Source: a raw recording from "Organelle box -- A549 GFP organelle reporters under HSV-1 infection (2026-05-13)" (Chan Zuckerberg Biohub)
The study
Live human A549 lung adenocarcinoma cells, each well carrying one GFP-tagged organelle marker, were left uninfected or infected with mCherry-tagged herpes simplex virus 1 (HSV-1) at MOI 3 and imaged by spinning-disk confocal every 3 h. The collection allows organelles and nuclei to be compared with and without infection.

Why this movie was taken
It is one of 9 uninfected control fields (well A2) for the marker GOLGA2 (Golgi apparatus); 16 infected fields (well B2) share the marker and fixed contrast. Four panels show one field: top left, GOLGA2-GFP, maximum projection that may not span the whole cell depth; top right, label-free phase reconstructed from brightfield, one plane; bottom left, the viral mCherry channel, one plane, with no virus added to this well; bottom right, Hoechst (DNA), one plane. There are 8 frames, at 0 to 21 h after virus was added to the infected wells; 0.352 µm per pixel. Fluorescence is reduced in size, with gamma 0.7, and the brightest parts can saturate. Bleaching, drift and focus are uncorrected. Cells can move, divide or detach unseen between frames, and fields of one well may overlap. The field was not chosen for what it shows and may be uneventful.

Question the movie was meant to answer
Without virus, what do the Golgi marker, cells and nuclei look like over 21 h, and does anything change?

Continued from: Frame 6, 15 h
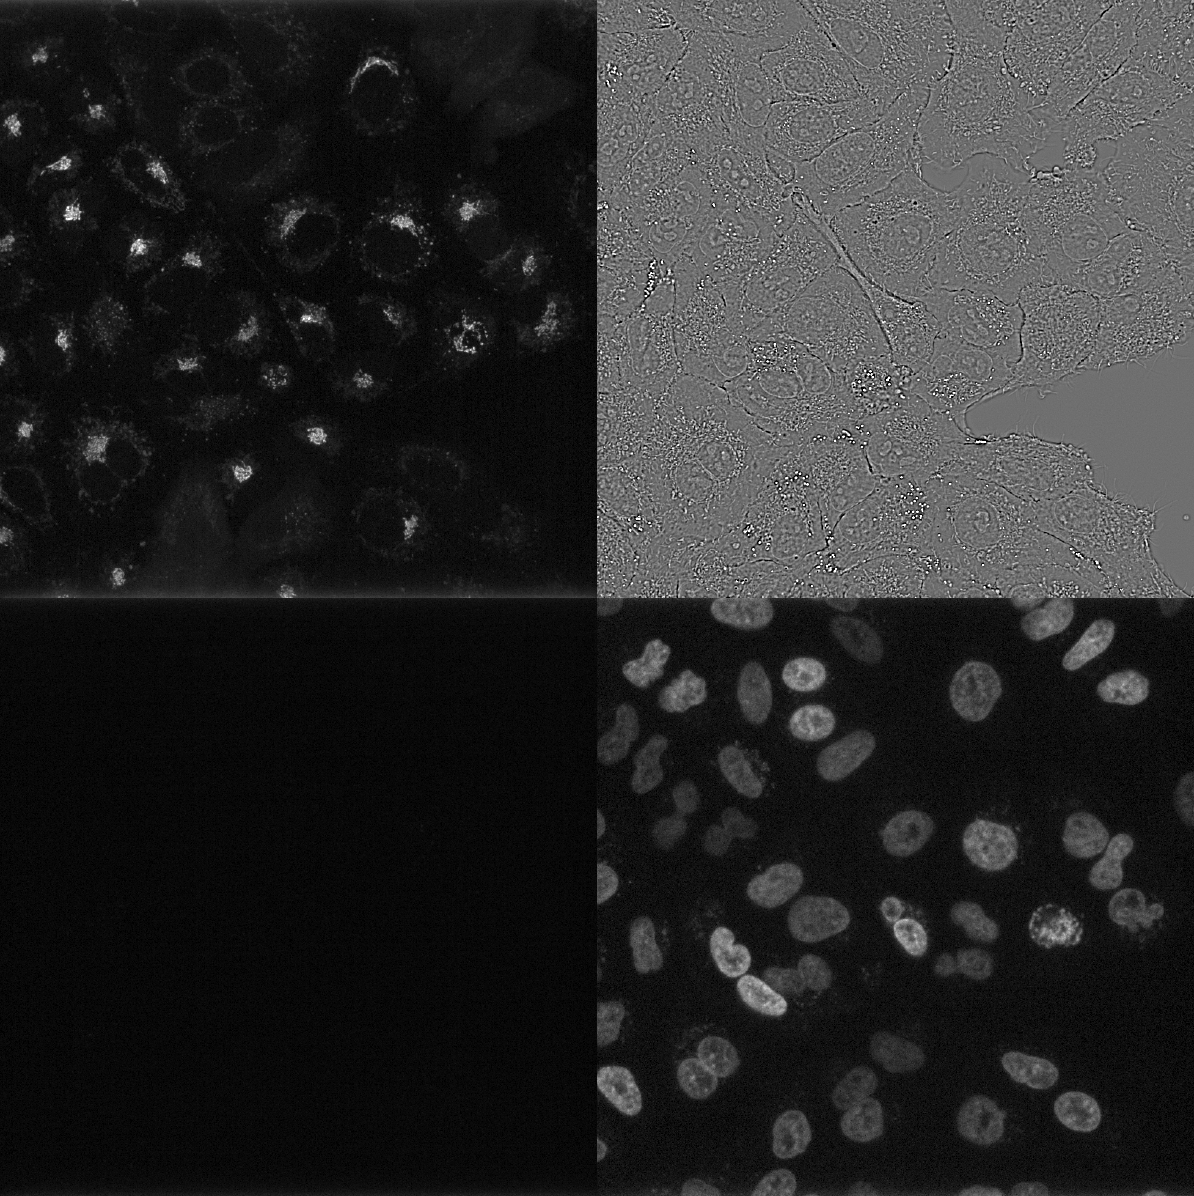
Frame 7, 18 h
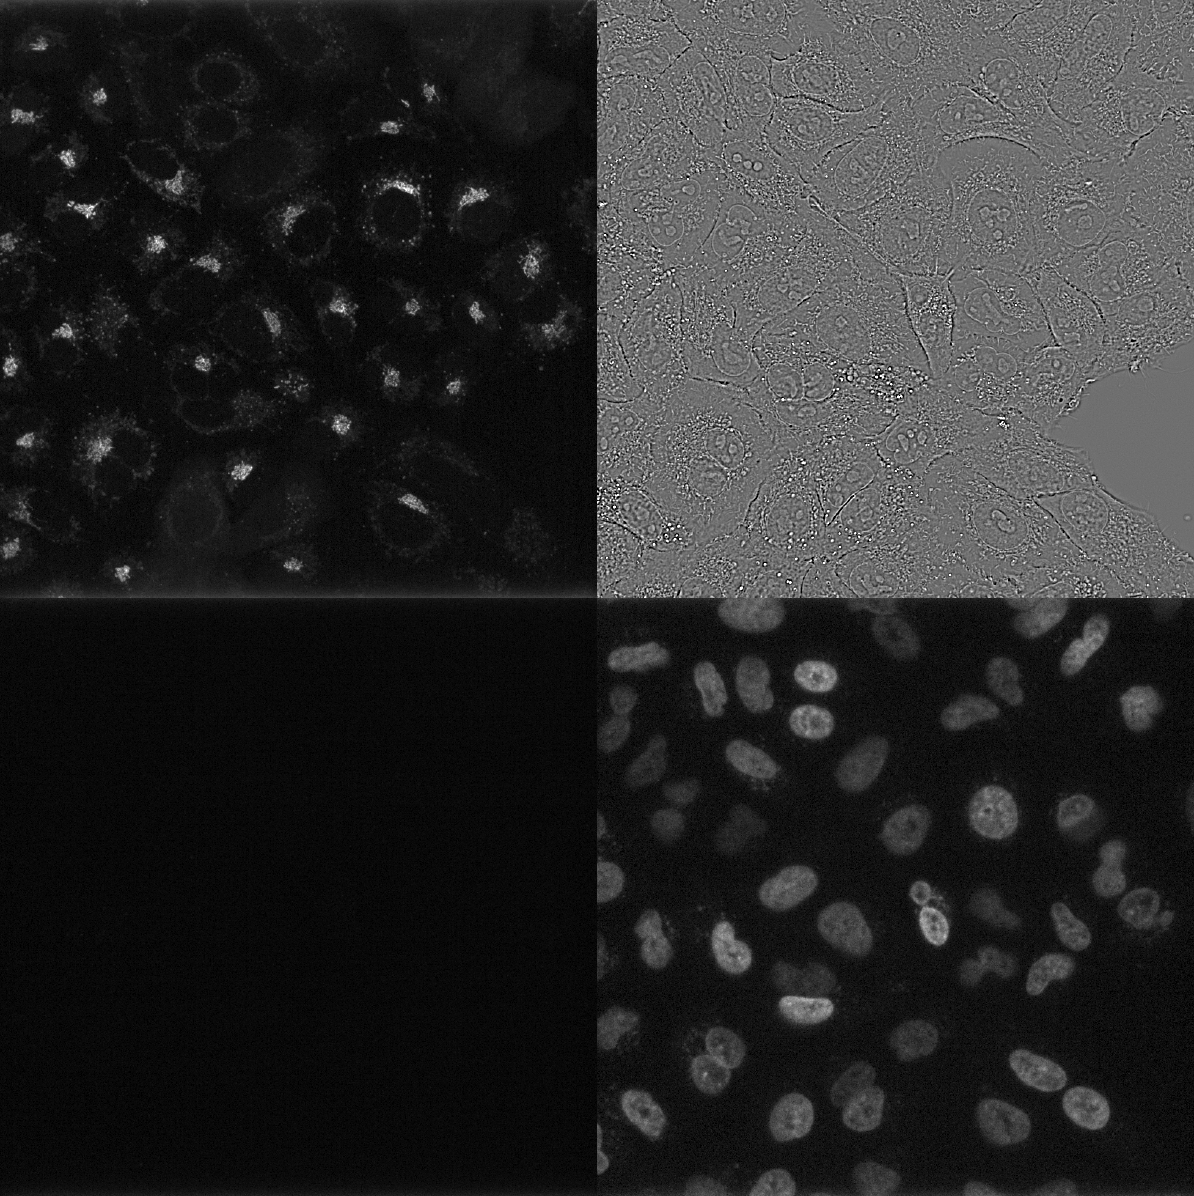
Mitosis leaves the Golgi dispersed only briefly in these uninfected cells. The late prophase or prometaphase cell has become two daughters with decondensed nuclei, and the GOLGA2 fragments that surrounded its chromatin at 15 h are now one compact cluster per daughter. A second cell, at upper right, went further: at 15 h it had a large interphase-looking nucleus capped by a GOLGA2 crescent, and now two smaller nuclei each have a cluster nearby. It probably entered mitosis, divided and largely regathered its Golgi within this one interval, so 3 h sampling can miss the dispersed state entirely.

No condensed chromosomes are visible now. The recent upper-left daughters have moved apart and their nuclei are smoother, probably as the cells spread after division.

The spindle-shaped cell has crawled on, thinning its trailing process; its nucleus, small Hoechst-positive satellite and Golgi moved together. Spreading neighbours have closed the remaining upper gaps, and the viral channel stays dark.

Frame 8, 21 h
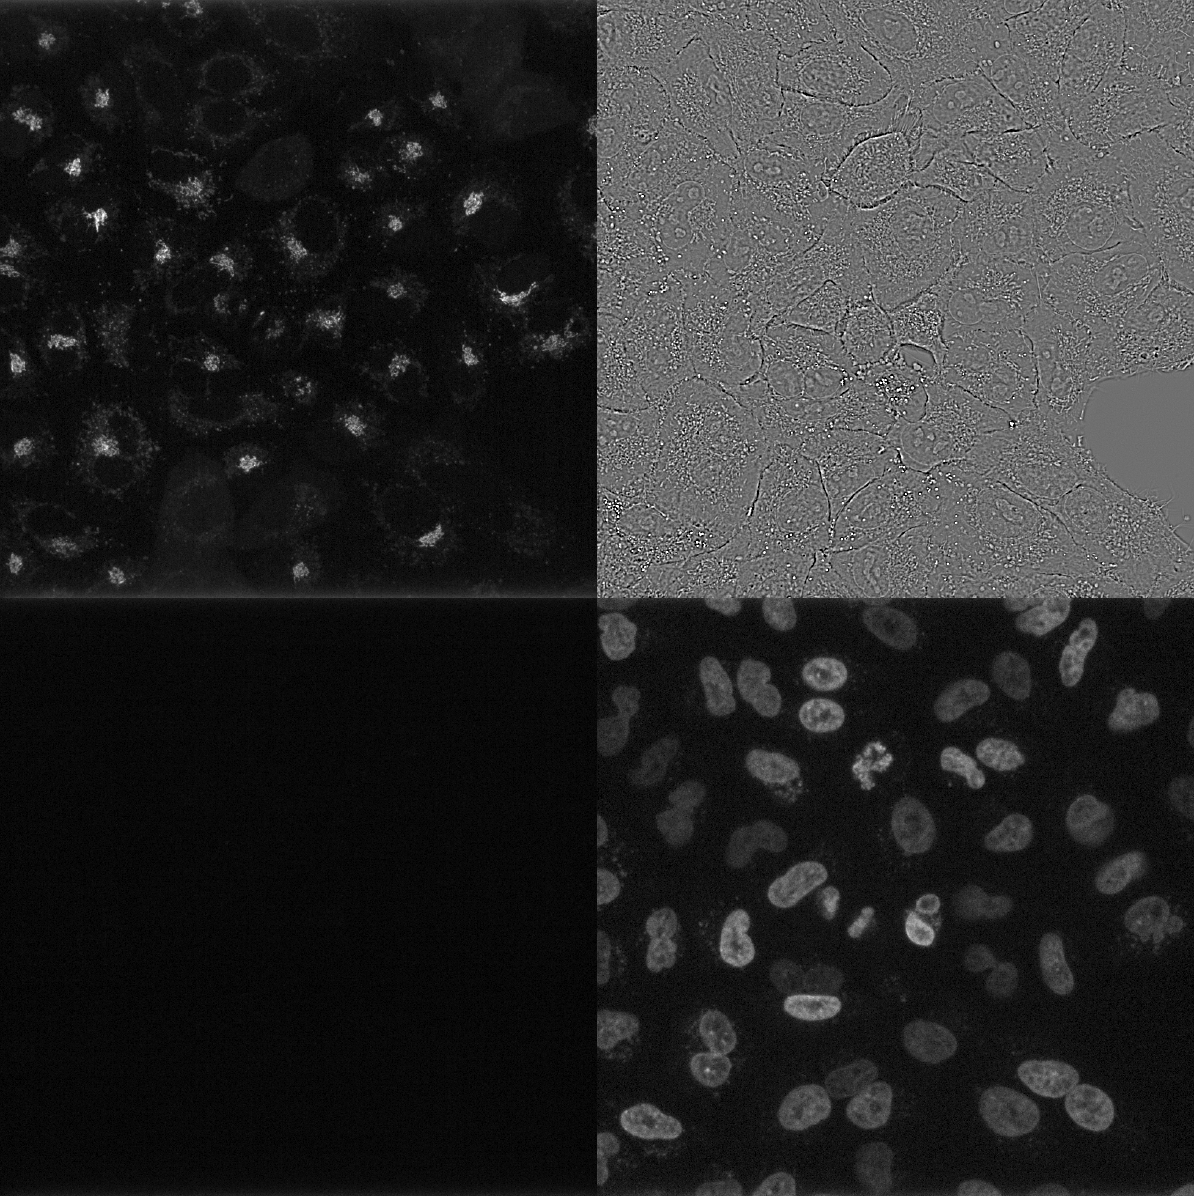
The uninfected cells are still cycling at 21 h, and three cells at different stages show how mitosis disperses and restores the Golgi. In the upper centre, a cell has rounded up with chromatin condensed into bright clumps, probably prometaphase, but its GOLGA2-GFP was already diffuse, so it says little about Golgi breakup. In the central island, a large nucleus with a compact cluster at 18 h has become two small chromatin bars in adjoining, still-rounded cells. Only faint GOLGA2 patches lie around them, as expected in telophase before stacks regather. Further right, the large nucleus capped by a GOLGA2 crescent has probably become the nearby pair of smaller nuclei, with one cluster each and matching total Hoechst. This was the cell whose Golgi had been ringed by puncta since 0 h, so that loose organisation did not prevent division.

The spindle-shaped cell has lost its long trailing process, probably by retraction, and is now compact, its Golgi still beside the nucleus. The anucleate cytoplast still holds scattered GOLGA2 spots. Most other Golgi remain juxtanuclear and the viral channel dark. Over 21 h, Golgi breakup in dividing cells was brief, but scatter also lasted for hours in an interphase cell and a cytoplast; lobed nuclei were common throughout.

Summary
These uninfected A549 cells keep GOLGA2-marked Golgi beside the nucleus, presumably by dynein transport along microtubules and matrix tethering, and take it apart mainly to divide. Between 0 and 21 h the islands crawled, divided and nearly closed the open substrate, from about a third of the field to 3%. Nuclei in view rose from roughly 40 to 60, although migration contributes. At 6 h one division left dense chromatin masses with GOLGA2 patches, and these became compact clusters by 9 h. A lower-island cell loosened its Golgi as its chromatin coarsened at 6 h and had probably divided by 9 h. Ragged patches in a new pair at 12 h had gathered by 15 h, and a Golgi drawn into strands around a nucleus with rim-condensed chromatin at 12 h had become two clusters. The clearest sequence was a compact Golgi at 12 h, fragments around condensed chromatin at 15 h, and one cluster per daughter at 18 h. One mitosis between 9 and 12 h apparently failed to separate its nuclei and pinched off an anucleate cytoplast with its own Golgi share. Prometaphase and telophase cells at 21 h show that cycling continued. A few cells carried only diffuse marker, including dividing ones.

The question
The movie answers the question clearly for baseline appearance and partly for dynamics. Without virus, most cells with well-localised GOLGA2 keep one juxtanuclear cluster from 0 to 21 h. Density rises, Golgi positions shift, and dispersal is mostly brief and tied to division (6, 12, 15, 21 h). Two exceptions lasted: one interphase cell kept about 15 to 20 puncta around its cluster from 0 to 18 h and then divided, and the cytoplast's Golgi became spotty. Nuclei are oval, but lobed ones are common throughout. Median nuclear Hoechst falls by more than half, most steeply before 3 h. Non-dividing nuclei dim too and sharper focus does not restore them, so bleaching or dye loss is likelier than focus or division alone; two other uninfected fields also dim and fill in. The viral channel stays dark. Sampling every 3 h can miss Golgi breakup entirely, and one control field cannot by itself show what HSV-1 changes. In one infected field viewed for comparison, most marked cells had scattered GOLGA2 by 15 h, far beyond the occasional scatter here.

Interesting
First, at 21 h several Golgi clusters sit in the waist or concavity of lobed nuclei. Microtubules and dynein focused at the centrosome might indent the nucleus there, or the Golgi may simply occupy the space. The position is fairly clear, the cause uncertain. Labelling centrosomes and lamin, then inhibiting dynein or depolymerising microtubules, would test it.

Second, binucleate cells seem to form and persist here. A large cell at lower left holds two nuclei, usually touching, and one main Golgi from 0 to 21 h without dividing. The central-island mitosis may show how another arises: the joined nuclei keep about as much Hoechst signal as the parent had, while the cytoplast beside them has almost none through 21 h. I am moderately sure, as Hoechst is a single plane. Whether such cells arrest is open: in A549, drug-induced cytokinesis failure activates p53 through Caspase-2 (PMC5287111), but fibroblasts made tetraploid with little damage kept cycling (PMC554097). Membrane labelling, full-depth DNA stacks, longer tracking and p21 staining would help.

Third, Hoechst-positive specks gather beside some nuclei, sometimes near the Golgi, and rise from about 2 detectable at 0 h to nearly 60 at 21 h, as in two other uninfected fields. They could be dye in lysosomes, mitochondrial DNA, autofluorescence or mycoplasma. Their presence is clear, their identity unknown. LysoTracker, a mitochondrial DNA label, unstained controls and mycoplasma PCR would separate these.

